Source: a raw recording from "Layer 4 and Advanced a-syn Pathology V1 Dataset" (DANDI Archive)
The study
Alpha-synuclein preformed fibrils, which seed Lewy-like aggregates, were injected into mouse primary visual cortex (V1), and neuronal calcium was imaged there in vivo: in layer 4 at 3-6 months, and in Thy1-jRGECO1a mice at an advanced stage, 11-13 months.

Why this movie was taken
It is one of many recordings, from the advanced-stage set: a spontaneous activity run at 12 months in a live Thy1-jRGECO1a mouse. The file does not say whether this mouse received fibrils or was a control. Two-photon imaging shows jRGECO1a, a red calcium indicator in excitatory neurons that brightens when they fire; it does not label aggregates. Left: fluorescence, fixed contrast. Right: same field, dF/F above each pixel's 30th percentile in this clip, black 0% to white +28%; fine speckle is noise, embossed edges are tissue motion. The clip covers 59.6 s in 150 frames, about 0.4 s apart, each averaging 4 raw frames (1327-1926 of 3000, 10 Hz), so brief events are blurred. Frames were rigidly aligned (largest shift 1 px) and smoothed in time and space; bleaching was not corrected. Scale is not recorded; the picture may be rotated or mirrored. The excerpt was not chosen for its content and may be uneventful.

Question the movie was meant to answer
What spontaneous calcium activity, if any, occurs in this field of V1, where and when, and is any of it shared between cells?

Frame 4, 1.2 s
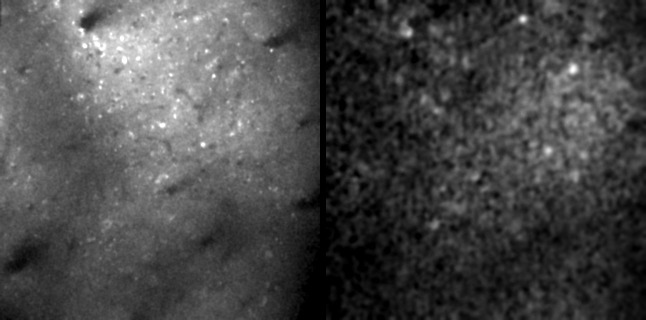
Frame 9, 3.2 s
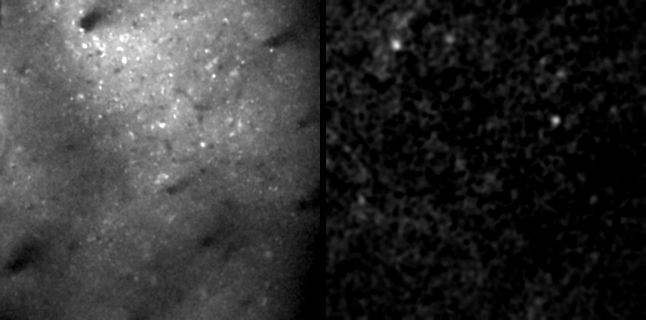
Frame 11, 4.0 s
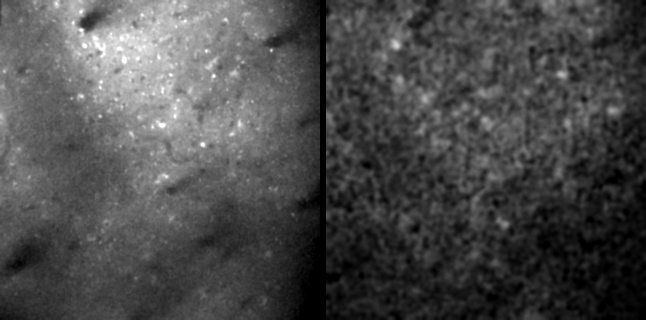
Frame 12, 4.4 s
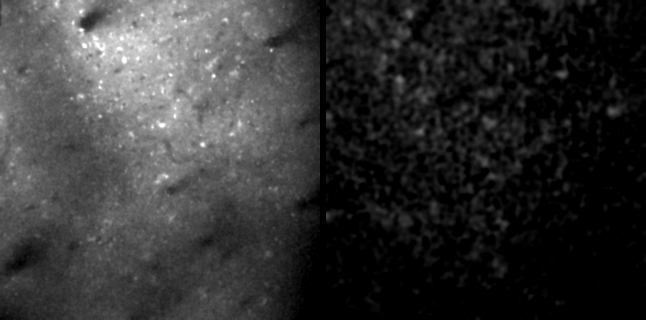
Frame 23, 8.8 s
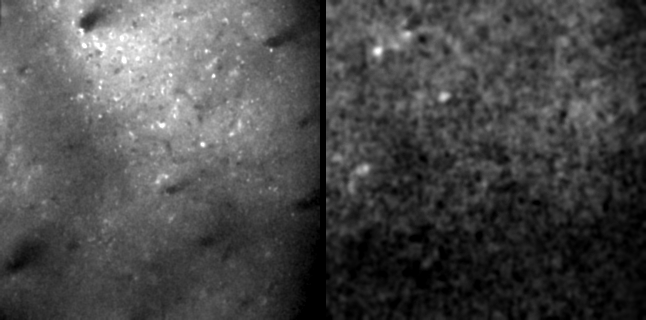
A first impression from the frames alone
Part of the same small ensemble may reappear in upper-right bursts 56 s apart. Seen: comparing close-ups, at least three compact sites lit at 1.6 s (one near the top of the patch and two lower in it) lie at the same relative positions as sites lit at 57.6 s. The upper one is also lit in the 28.4-29.6 s burst and alone or in small groups at about 35.6, 37.2-38.8 and 56.0-56.8 s. At 28.8 s the two-lobed core and lower-left sites mostly differ. Established: recurrent ensembles occur in spontaneous V1 activity in other work. Inference: one local circuit with a stable core and changing partners may be recruited repeatedly. The notes compared regions, not individual members. Rival: a repeated focal offset would reveal the same structures each time.

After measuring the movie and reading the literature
Same few brain sites light up twice
In one minute of spontaneous activity in a mouse's visual cortex, three to five of 39 bright cell-sized spots in one region lit up in both of two bursts 56 seconds apart, but the brain sat in a similar shifted position both times, so a recurring group of neurons is likely rather than proven.

Spontaneous activity in V1 often comes as brief bursts in which a few excitatory cells fire together. The reader thought sites in an upper-right burst at 1.6 s lit again at 57.6 s, and suggested a local circuit with a stable core.

The limits come first. Axial position is not measured, behaviour is not stored, and there are only two bursts. Outside them, the evidence for a group rests on one event at 14.4 s: without it, correlation among the sites disappears once motion is regressed out (mean r 0.014, p=0.28). Automatic choice of burst windows reduces the upper-right overlap to three sites (familywise p=0.51); over the whole field it is suggestive (p=0.07).

What is seen: in the windows the reader named, 5 of 39 blindly detected upper-right sites are on in the first burst, 7 in the second, and all 5 are shared, where 0.9 is expected (p=4e-5). The 28.8 s burst shares one with each, about chance. Strict thresholds weaken the result. After the harshest motion and plane regression three sites, S1, S3 and S6, still overlap (p 0.02-0.06).

Membership needs correcting. The strongest repeated site, S1, lies above the patch. The reader's 'upper one', S2, is largely predicted by image motion and is not clearly the object lit at 28.8 s.

The serious rival is brain movement. Both bursts occur at similar sub-pixel displacement with a dip in image similarity, and unlit tissue also looks somewhat alike. Yet frames matched to the first burst leave S1, S3 and S6 dark, and S1 lights with S5 at 14.4 s and with S3 at 44.8 s at other displacements. No good match exists for the second burst.

Processing: frame averaging and temporal smoothing blur timing but cannot carry a signal across 56 s; a single plane with rigid alignment leaves axial and sub-pixel motion in, and dF/F embosses it, so it could have produced the weaker members. A 60 s excerpt limits the count to two bursts.

Best reading, about 50%: three to five sites were co-recruited twice, with changing partners. Wiring, a movement or arousal drive, and pathology are untested.

Comparable recurrence appears in one of four other movies, from another mouse; this mouse's other fields do not match. The nearest known paper, PMC8376248, already establishes recurring V1 ensembles with core and flexible members; PMC8643497 reports altered correlation in fibril-seeded somatosensory cortex. What is left as new is one thin further instance. The record does not report it.

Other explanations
1. Repeated axial or lateral offset reveals the same structures: about 30% as main cause, and a contributor in any case. For: both bursts at similar displacement (dy/dx -0.15/-0.35 and -0.1/-0.25 px) with image similarity dips (0.937, 0.918); unlit tissue at 145-147 also resembles burst 1; burst 1 is the nearest plane match to burst 2; held-out correlation beyond 14.4 s disappears with motion regression. Against: quiet frames matched to burst 1; S1+S5 and S1+S3 re-light at other displacements.
2. Movement or arousal drives the same responsive cells without a dedicated circuit: a cause within the 50%, perhaps half of it. Both bursts coincide with image displacement; behaviour is not stored, so untested.
3. Chance or choice of windows: about 15%. For: familywise p 0.07 (whole field) and 0.51 (upper right with automatic windows). Against: p=4e-5 with the reader's windows, and 5 of 6 other burst-pair combinations with these two bursts overlap by at most 1 (a check covers all six, each 1).
4. Neuropil leakage: about 5%. Surround subtracted; the 28.8 s burst, with the strongest upper-right background rise, does not light the set.

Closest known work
Nearest: PMC8376248 (opened; Long-term stability of cortical ensembles). Same: spontaneous co-active groups in mouse V1 recur, with core cells and rotating partners, tested with circular-shift surrogates. Differs: GCaMP6 in layer 2/3, 5-min sessions over weeks, many cells and repeats, three planes. Left as new: only one more instance, two bursts, in a 12-month jRGECO1a mouse of unknown injection group.
PMC8643497 (opened; Cortical circuit dysfunction in a mouse model of alpha-synucleinopathy): fibril-seeded mice, two-photon imaging at 10 Hz, more spontaneous activity and higher pairwise correlation during whisking, no stationary difference. Differs: somatosensory cortex, striatal seeding, 9 months, pairwise correlations rather than burst membership.
PMC7318612 (not opened, abstract only; Correction of z-motion artefacts): z-motion artefacts are an inevitable problem of multiphoton imaging in behaving animals, the main rival here.

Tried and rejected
Lateral shift alone as the cause (quiet matched frames). S2 as a recurring 28.8 s member (off position, below threshold). Same sites in this mouse's other sessions (no field match; the movie matched to itself scores 0.79, others 0.07-0.08). Sites leading the neuropil (not resolvable with 0.4 s frames and 1-2-1 smoothing). A second recurring set at 19.2 and about 41 s includes two detections of probably one structure (286,111 and 283,116) and was not pursued.

